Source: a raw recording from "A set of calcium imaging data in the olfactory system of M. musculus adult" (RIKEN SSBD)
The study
In vivo two-photon GCaMP imaging of sensory neurons, their axon terminals in glomeruli, and mitral/tufted cells, comparing activity during nasal airflow (natural breathing, artificial sniffing or continuous flow) and during odors at several dilutions.

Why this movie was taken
It is one trial of a series pairing two odors (acetophenone, guaiacol) with periodic or continuous airflow. The file labels suggest acetophenone 1:100 under continuous airflow; the odor itself may be pulsed. The strip lies in the olfactory bulb; the signal is thought to be from mitral/tufted cell dendrites in glomeruli (inferred). GCaMP variant is not recorded. Both panels show the same 509 x 24 µm strip, about 0.66 µm per displayed pixel. Top: fluorescence (gray, brighter when calcium rises). Bottom: dF/F against the 47-52 s mean, 4 µm blur: black no change, red +30%, yellow +80%, white +150% or more, blue -25%, cyan -50%. The 207 frames, 0.106 s apart, each average 3 scans and cover 47.0-68.8 s of a 76 s recording. Odor time is not recorded; about 54 s is estimated from sampled trials of the series. No motion or bleaching correction; no breathing trace.

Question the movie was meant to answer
Does fluorescence along the strip change around the estimated odor time, where, in which direction, and with what time course?

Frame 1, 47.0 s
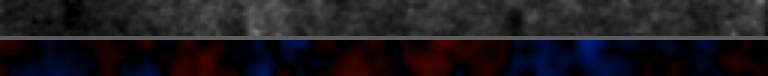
The strip crosses the glomerular layer of a living mouse's olfactory bulb, where the GCaMP signal is thought to come from mitral and tufted cell dendrites. In the mouse, sensory neurons expressing the same odorant receptor converge on a few glomeruli and release glutamate onto these dendrites. Depolarization and spiking then let calcium in, and GCaMP brightens. Local interneurons, including periglomerular and granule cells, inhibit the mitral/tufted cells, so an odor can raise calcium in some glomeruli and lower it in others. Many sensory neurons also respond to the mechanical force of airflow, so nasal flow alone can drive the bulb. Here the flow is probably continuous, which would remove the usual sniff rhythm, and the trial asks what acetophenone adds to or subtracts from that flow-driven state.

At 47.0 s, before the estimated odor time, the dendrites appear to be at rest or under steady drive. Resting fluorescence is dim and mottled, with one modestly brighter patch that probably reflects denser or better-labelled dendrites, and small dark gaps that may be vessels or unlabelled cell bodies. Weak rises and dips, mostly well under 30%, lie side by side; in one frame they cannot be told from photon noise, and no glomerulus stands out as activated or suppressed.

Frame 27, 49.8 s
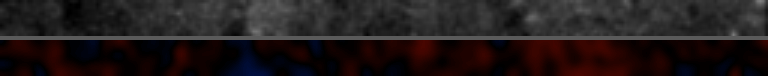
The mitral/tufted dendrites are still in their pre-odor state, but single glomerulus-sized groups now and then brighten together for a fraction of a second. The clearest case lies beyond the dark gap farther from the bright patch: at 49.3-49.5 s dendrites across about 70 µm rise together by about 10%, stop sharply at both borders, and are nearly back to baseline 0.1 s later. The bright patch does the same by about 12% at 48.1 s. At 47.4 and 48.4 s the first stretch is instead about 5% low while its outer neighbour is about 6% high, with the border in the same place as in the later burst.

The shared border refines the earlier note: photon noise alone would not fill whole blocks, so some of this is probably real. Dendrites in one glomerulus share sensory input and are electrically coupled, so their calcium can rise and fall together. Spontaneous bursting or leftover airflow drive could each explain it. An odor response would have to outlast this flicker.

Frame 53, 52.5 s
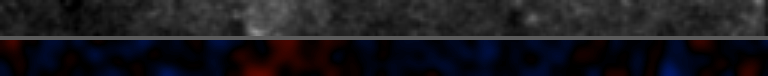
The mitral/tufted dendrites are still in their pre-odor state, and their glomerulus-sized groups look active independently. At 50.2 s, dendrites on one side of the bright patch are raised together by only about 7% over at least 100 µm, and the rise stops at the dark gap bordering the patch. It is gone by 50.7 s. The patch itself brightens by about 9% at 50.5 s, when that neighbour is already falling. The stretch beyond the far gap dips by about 4-7% at 50.7-50.9 s and recovers by 51.1 s.

A rise that fades within half a second would fit a brief shared burst, probably spontaneous or driven by leftover airflow, followed by calcium clearance and GCaMP decay. The even filling up to an anatomical border makes sideways tissue movement less likely as the cause. The stretch beyond the far gap flickers more than twice as much as the one between it and the patch, which suggests more spontaneous firing there. The groups show no common rhythm, as expected under steady flow.

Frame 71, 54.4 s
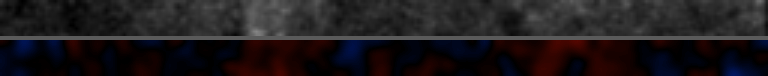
The mitral/tufted dendrites show no lasting odor response by 54.4 s, although the estimated odor time has just passed; the odor may not yet have reached the receptors, or these glomeruli may respond later or not at all. The outer of the two groups beyond the far gap instead makes a weak rise: it brightens by about 5-7% across some 80 µm at 53.1 s and stays up until about 53.6 s, which is longer than the earlier flicker. Its inner neighbour was slightly raised at 52.8 s and then stays near baseline.

The border between them matches the earlier one, which strengthens the idea of separate glomeruli. Over the whole pre-odor period, though, the two rise and fall without relation to each other, so independent bursts explain them better than mutual inhibition.

Near 53.7-53.8 s nearly the whole strip is raised by about 2-6%, then falls back unevenly by 54.1 s. That brief, shared rise could be common airflow drive or a small shift in focus.

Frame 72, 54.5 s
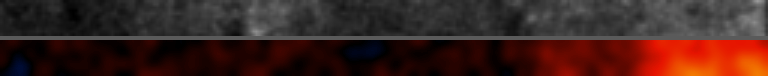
The mitral/tufted dendrites of the outer group beyond the far gap have begun what is probably an odor response. Between 54.4 and 54.5 s their calcium jumps from about baseline to roughly 30-50% above it, across about 90 µm, and their raw fluorescence brightens too. This is far larger than the earlier flicker, and it comes close to the estimated odor time, although a large spontaneous burst is still possible until it proves to last.

The rise stops near the border seen before, which supports a single glomerulus as the unit. Sensory axons there probably release glutamate together, and in other work external tufted cells and electrical coupling amplify such input, which could explain the abrupt, nearly uniform onset. The inner group is raised by about 12%, and most of the remaining strip only faintly, perhaps through weak shared drive or out-of-focus light. A focus shift alone would hardly favour one group so strongly. No group is clearly suppressed.

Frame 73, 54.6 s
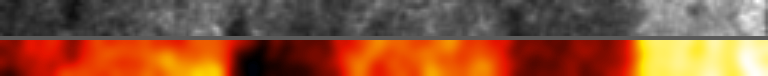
The odor response has probably spread to several glomeruli, with mitral/tufted dendrites in separate groups now admitting calcium almost together. Within about 0.1 s the outer group beyond the far gap climbs from roughly 30-50% to about 100-140% above baseline. Two groups that were near baseline jump to roughly 35-65% over most of their width: one about 150 µm wide ending at the dark gap beside the bright patch, weaker toward its far end, the other about 110 µm wide between that patch and the far gap. Sensory axons with different receptors may be recruited by the same acetophenone plume, the outer group first because its input is stronger or more sensitive. A sudden airflow change remains possible.

The bright patch stays near baseline and the inner group below 20%, unlike their neighbours. They may lack matching receptors, or local interneurons may be holding them down; neither falls clearly below baseline. Such sharp borders make a focus shift or out-of-focus light unlikely as the main cause.

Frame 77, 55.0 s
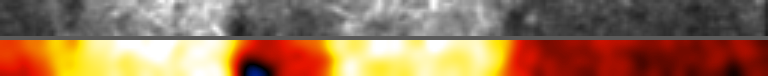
The glomeruli now follow separate time courses. The outer group, first to respond, peaks near 54.6 s and falls from roughly 100-140% above baseline to about 15% by 55.0 s. The two later groups climb to about 140% by 54.7 s, pass 150% through 54.9 s, then dip to roughly 100-150%; their true peak lies above the display limit. Branching dendrites light up inside them.

The outer group's early onset and fall suggest a brief burst, ended probably by weakening input or by local inhibition recruited as its neighbours peaked, with calcium clearance and GCaMP decay setting the speed. It does not drop below baseline, so inhibition is unproven.

The strongest rise beside the bright patch spans only about 100 µm; dendrites beyond a narrow dark band rise less, so the earlier 150 µm group is probably two units. The patch rises weakly, mainly near its neighbours, perhaps from spillover of light. One small spot just inside its edge, where resting fluorescence is brightest, instead falls to about 13% below baseline. That could be local inhibition or slight movement.

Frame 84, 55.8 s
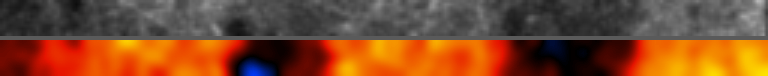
The glomeruli now respond in a repeating sequence, with the outer group again leading. Its mitral/tufted dendrites jump from about 24% to 120% between 55.1 and 55.3 s, while the two later groups are still falling. Those two then surge to about 150% by 55.5 s and sink to about 40-60% by 55.8 s, just as the outer group starts rising again. The cycle lasts about 0.6-0.65 s.

This corrects my reading of the outer group's fall as the end of a brief burst: it was the first cycle. Pulsed odor could drive the rhythm; breathing is less likely, since no such beat was present before the response. Stronger or more sensitive sensory input would explain the outer group's lead of about 0.1-0.2 s, and calcium clearance must be quick enough to follow each cycle. In other work tufted and mitral cells differ in latency more than their sensory input does (PMC6597857), so the lead could also arise in the bulb.

The inner group drifts to a few percent above baseline. The spot inside the patch's edge falls further, to about 20% below baseline, and does so in the same place in other trials of this odor, which favours inhibition by active neighbours over chance movement.

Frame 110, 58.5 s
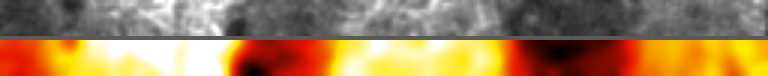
The glomerular response is now a sustained, rhythmic drive about 4 s after onset, beating every 0.6 s. The group beside the patch's dark gap shows little adaptation, still peaking near 140% above baseline at 56.7 and 58.5 s and beyond the display limit in places. Its partner between the patch and the far gap weakens, from about 150% or more in the first cycles to about 115% at 58.5 s, which suggests fading sensory input or growing inhibition there. Both sink to about 45% at 57.6 s, so calcium never fully clears before the next input. The outer group keeps its own phase and size: it reaches about 130% at 57.2 s as the others decline, and is down to about 25% at 58.1 s. Shared rhythmic input with different latencies would explain this, with inhibition perhaps sharpening each fall. So steady a beat suits timed odor pulses better than free breathing.

The dip inside the patch's edge shrinks from about 56 s and is gone by 58.1 s, where the same dendrites are briefly raised. Inhibition that fades, or a slow tissue shift, could do this. The inner group stays weakly raised, by about 5-15%.

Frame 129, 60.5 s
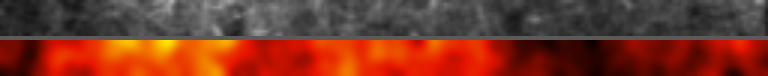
The glomeruli are still driven in strict time, with an input every 0.6 s. At 58.9 and 59.5 s the outer group's mitral/tufted dendrites sit at roughly 115-130% above baseline while the two later groups have sunk to about 25-45%; at 59.2 s the pattern reverses. At 59.9 s all three are falling together, because the outer group is at its trough while the later ones are still on their way down, and by 60.2 s all exceed about 100%. No cycle is late or missing. Such regularity fits timed odor pulses; free breathing would vary more, though a pulsed change in airflow is not excluded.

By 60.5 s the outer group is below 20% and the later groups are at about 35-50%, as in an ordinary trough. The group between the patch and the far gap now peaks at only about 105-110%, so its response keeps weakening while its partner holds near 135-140%.

The dendrites beyond the narrow dark band rise only about 35-40%, in step with their strong neighbour, and return to about 10% between beats. They may receive weaker input or collect scattered light. The inner group stays 5-18% above baseline, so its suppression remains unsupported.

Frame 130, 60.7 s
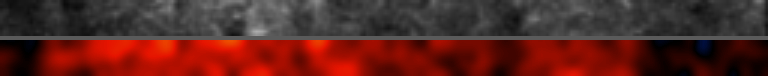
The driven glomeruli are now low together because the next sensory input has not arrived. The outer group has begun each rise 0.6 s after the last, and another was due just before this moment. Instead, its mitral/tufted dendrites fall almost to baseline while calcium in the later groups drops to about 25% and 15% above it. At no earlier trough did the outer group sink this far, so a beat has probably been missed rather than merely delayed, and the odor drive may be ending.

The inner group does the opposite: it goes from about 8% to 18% above baseline within 0.1 s, across about 70 µm. The rise stops sharply at the border with the outer group. It may reflect release from inhibition by the outer glomerulus or simply a spontaneous burst, since it is not much larger than the pre-odor flicker. A tiny dip within the outer group is too small to show suppression.

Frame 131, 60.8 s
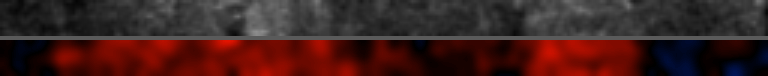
The drive to the glomeruli has lapsed long enough for calcium to clear almost completely in one of the two later groups. Mitral/tufted dendrites between the bright patch and the far gap drop from about 15% above baseline to about 6% within 0.1 s. The other later group falls in step, from about 25% to 14%; it started from a higher level, as it has at every recent trough, so no residual input is needed to explain the difference. Calcium in both roughly halves every 0.1 s, and the incomplete clearance seen in earlier troughs therefore reflected the short interval between inputs.

The outer group has not begun its usual next rise and sits at baseline, slightly below it in patches, as do dendrites beyond the narrow dark band. That could be after-inhibition from local interneurons, but it is within the pre-odor flicker. The inner group stays evenly raised by about 18%, which fits release from inhibition or a spontaneous burst. The odor drive is probably ending, since the overdue beat has still not come.

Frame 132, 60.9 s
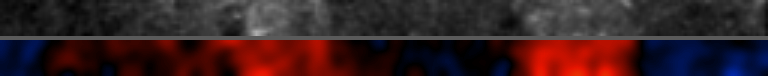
Both strongly driven later glomeruli have now nearly cleared their calcium. The mitral/tufted dendrites on the near side of the patch's dark gap fall from about 14% above baseline to about 6% within 0.1 s. They lag the group between the patch and the far gap by only about a frame, as expected from their higher starting level. That other group now lies at baseline, with spots slightly below.

The outer group moves from patchy dips to a low state across most of its width, about 6% below baseline and stopping at its border with the inner group. After-inhibition or loss of tonic airflow drive could do this, but so small a drop needs to last before it can be trusted.

The inner group strengthens to about 24%, and the bright patch holds about 18%. The weakly driven groups are thus up while the driven ones are low, which fits release from lateral inhibition, although spontaneous activity remains possible. The odor drive is probably ending, unless another beat follows.

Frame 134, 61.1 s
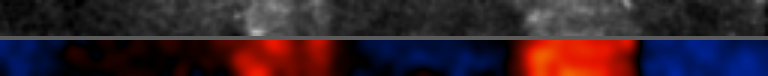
The bulb is changing over from the odor-driven glomeruli to the weakly driven ones. The inner group's mitral/tufted dendrites climb from about 24% to 33% above baseline, up to 45% in places, and their raw fluorescence brightens. This now clearly exceeds the pre-odor flicker, so a mere spontaneous fluctuation is less likely than I judged at 60.7 s. Their calcium has ramped over about 0.4-0.5 s, more slowly than the 0.1-0.2 s odor-driven jumps, which suits gradual release from inhibition or rebound firing better than a synchronous sensory volley. A late sensory input remains possible. The bright patch stays near 20%.

The outer group sinks further, to about 11% below baseline across its whole width, and the group between the patch and far gap slips to about 4% below. The outer dip is still modest, but its spread and persistence make after-inhibition or lost airflow drive more plausible than noise. Opposite changes at a sharp border argue against focus drift, and bleaching would not deepen this fast. No new odor-driven beat has arrived.

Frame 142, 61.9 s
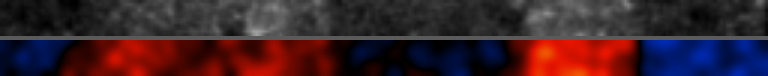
The glomeruli have settled into a post-drive state, some held up and others held down. The inner group's mitral/tufted dendrites stop ramping and hover at about 25-35% above baseline. The bright patch stays near 15-20%. The outer group stays about 11-13% below baseline, as it has for about a second. That outlasts the pre-odor flicker and makes real suppression more likely, through after-inhibition or lost tonic airflow drive.

The two later groups, previously driven together, now part. The one beside the patch's dark gap creeps up from about 2% to 14% over 0.8 s, most in its half away from the gap, where it reaches about 25% at 61.9 s. Its partner sits about 5% low and only drifts back towards baseline. Without an outer-group rise or a fast jump, this looks more like rebound or spontaneous firing than the usual odor beat, though it could be a weak new input beginning.

Dendrites beyond the narrow dark band stay low beside this rising neighbour, which supports a separate unit.

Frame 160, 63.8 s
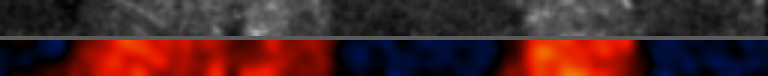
The weakly driven glomeruli stay active while two formerly driven ones, the outer group and the one between patch and far gap, stay quiet, now about 3.5 s after the last clear beat. The inner group's mitral/tufted dendrites rise again, from about 30% to 50% above baseline at 63.0-63.3 s, up to 70% in places, then ease to about 34% by 63.8 s. Further bursts thus ride on the raised level, so a single rebound is unlikely. Sustained disinhibition or a slow sensory input would fit.

The group beside the patch's dark gap hovers around 10-25%, sags to about 9% by 63.5 s, then climbs to 26% within 0.3 s, with fine oblique processes brightening. Its former partner stays slightly below baseline, so this is probably a local burst rather than a shared odor beat returning.

The outer group recovers slowly from about 11% to about 5% below baseline. That argues against bleaching and suits fading after-inhibition or returning airflow drive.

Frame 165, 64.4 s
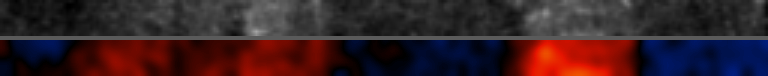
The burst in the group beside the patch's dark gap is ending while the inner group keeps firing, so the two appear to be driven separately. Calcium in the first group's mitral/tufted dendrites slides from about 26% above baseline at 63.8 s to 10% by 64.4 s, with a small, partial rebound at 64.1 s. This fall is slower than the halving every 0.1 s seen when the odor beat stopped, so some firing probably continued through it. The bright patch peaks near 25% at 63.9 s and then eases to about 14%, perhaps sharing some of that input.

The inner group's dendrites fluctuate between about 27% and 37%, which requires continuing input or firing, since GCaMP decay alone would have brought them to baseline well within this time. The outer group sits about 4-8% below baseline. These small ups and downs lie within the flicker, so they neither prove nor refute a steady recovery, and fading after-inhibition or returning airflow drive remain the likely reasons for its smaller dip. No odor-like beat returns.

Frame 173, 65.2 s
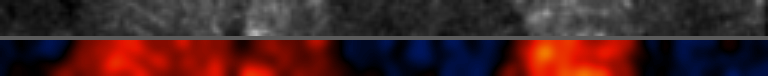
The two active glomeruli keep firing in small bursts on top of a raised calcium level. In the group beside the patch's dark gap, the mitral/tufted dendrites regain about 16% above baseline at 64.5 s, just as the inner group eases to about 21%. The inner group then bursts: it climbs from 28% to 44% between 64.9 and 65.1 s, up to 60% in places with raw fluorescence brightening, and is already down to 33% by 65.2 s. The other group instead climbs steadily, from 12% at 64.9 s to 22% at 65.2 s, and is still rising as the inner group falls.

The two rises overlap but differ in speed and in timing, so separate local firing explains them better than one shared input. A brief focus shift would have moved both at once.

The partner between patch and far gap stays slightly low, so the odor beat has not returned. The outer group rises to about 3-5% below baseline although its inner neighbour stays active, which gives little support to inhibition scaling with that neighbour's firing.

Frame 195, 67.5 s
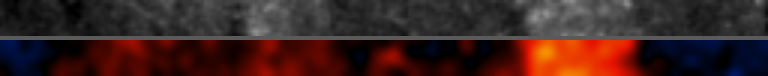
The two active glomeruli keep to separate time courses. In the group beside the patch's dark gap, the mitral/tufted dendrites sag to about 14% above baseline at 65.6 s, then move between 12% and 26% up to 66.4 s while the inner group eases from about 36% to 27%. Between 67.2 and 67.5 s they reverse: the first group drops from about 25% to 8%, its oblique processes dimming, as the inner group climbs from 23% to 40%.

The inner group has stayed raised for over 6 s, which a passive calcium tail could not explain. Persistent sensory input or lasting disinhibition would fit; direct inhibition between these two groups is untested.

The outer group has come up to about 3-6% below baseline and touches it at 67.2-67.3 s, so its suppression is fading. The partner between the patch and far gap rises by about 5% at 67.3-67.5 s, mostly in one small spot, as the neighbouring inner group brightens. That is small but above its own flicker, and may reflect weak shared drive or scattered light. The odor beat has not resumed.

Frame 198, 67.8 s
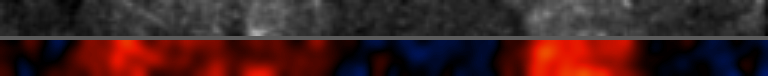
The two active glomeruli trade places again, within 0.3 s. In the inner group, mitral/tufted dendrites peak at about 48% above baseline at 67.6 s, then ease to about 29% by 67.8 s, which fits partial calcium clearance after a burst on a still raised level. Meanwhile the group beside the patch's dark gap climbs stepwise from about 8% to 18%, highest (about 33%) in a zone roughly 30-40 µm wide where an oblique process reappears. Such a focal, gradual rise suggests firing in a few cells rather than a volley across the glomerulus, though a slight focus shift could also bring that process into view.

The partner between patch and far gap slips to about 2% below baseline, slightly more in patches, so its small spot at 67.5 s led nowhere. The outer group lies within about 1% of baseline. No odor beat returns.

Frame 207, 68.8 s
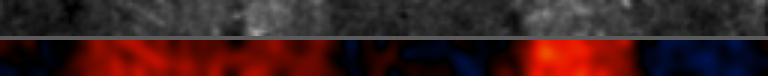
The inner glomerulus dips and then fires one more burst before the movie ends, still well above its pre-odor level. Its mitral/tufted dendrites first sink to about 16% above baseline at 68.2 s, their lowest level since the 61 s ramp. They jump to 36% by 68.4 s, reach about 44% at 68.5 s and ease to 27% by 68.8 s. Their raised level is therefore probably kept up by repeated bursts rather than one steady input.

The group beside the patch's dark gap rises from about 15% to 25% and falls back at nearly the same time. Since these two groups have otherwise fluctuated without relation to each other, one overlap is weak evidence for a common drive such as airflow. The partner between patch and far gap shows small raised spots at 68.4 s, averaging about 6%, again together with its inner neighbour.

The outer group hovers between baseline and about 4% below it, so its suppression has almost faded. The odor beat has not returned, yet the inner group, the bright patch and the gap-side group remain raised about 8 s after it ended.

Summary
Each glomerulus pools sensory axons of one receptor type onto mitral/tufted dendrites, and local interneurons inhibit those cells. GCaMP brightening here probably reports calcium entering the dendrites as they depolarize and fire. From 47.0 to 54.4 s, glomerulus-sized groups flickered independently by at most about 12%, with no common rhythm. At 54.5 s the outer group jumped, and by 54.6 s two later groups had followed; these soon passed 150% above baseline, while the inner group stayed weak. All three then beat ten times, strictly every 0.6 s, with the outer group leading by about 0.15 s in each cycle. This fits timed odor pulses arriving with different latencies. One later group weakened from 150% or more to about 106%, while the other two kept most of their size. After the last beat at 60.3 s the next was missed, calcium halved about every 0.1 s, and the driven groups had largely cleared by 60.9 s. From 61.1 s the inner group stayed raised, mostly by 25-50% in bursts, to 68.8 s, as did the bright patch and one formerly driven group more weakly. The outer group fell about 12% low and crept back almost to baseline. Release from inhibition, after-inhibition or changed airflow drive could explain these after-states.

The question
Yes, fluorescence changes close to the estimated odor time: it rises in three groups, the outer one at 54.5 s and two others by 54.6 s, with sharp borders. The rises recur every 0.6 s until 60.3 s and largely clear by 60.9 s. During the drive no whole group falls below baseline; only a spot inside the bright patch's edge dips by about 20%, until about 58 s. Afterwards changes run in both directions: the inner group, patch and gap-side group are raised, and the outer group is low, then recovers. The same spatial pattern, beat and after-states recur in another acetophenone trial with continuous airflow, while guaiacol trials instead drive the inner group hardest and soon suppress the outer one. An airflow change alone therefore cannot explain the pattern. The beat is absent before the odor here but present in the outer group before odor under periodic airflow, so free breathing is unlikely; pulsed odor and airflow pulsed along with it are not separated. Peaks above 150% are clipped, and odor time was not recorded.

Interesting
1. The outer group leads by about 0.15 s in every cycle. Its receptors may be more sensitive, or inhibition may end its bursts early; mitral/tufted latencies can also differ beyond what sensory input explains (PMC6597857). I am confident of the timing and unsure of the cause. Faster imaging across dilutions would test whether the lead shrinks as concentration rises; blocking local inhibition would test the early fall.

2. The inner glomerulus responds weakly during the drive, then stays raised for nearly 8 s after it. Under guaiacol the same glomerulus is strongly driven and then falls below baseline, so its after-state depends on the odor. Disinhibition or slow sensory input could do this. I am confident that it persists, but not of its mechanism. Imaging its sensory axon terminals would separate the two: quiet terminals would favour a circuit origin within the bulb.

3. The outer group falls about 12% below its pre-odor level and recovers over some 6 s. Under periodic airflow the same group follows each sniff before the odor, and after acetophenone that rhythm is nearly lost for about a second. After-inhibition, or receptors briefly unable to follow airflow, could explain both. I am fairly sure the dip is real, since adjacent groups change oppositely and it recurs. Stopping the airflow or blocking GABA receptors would test it.

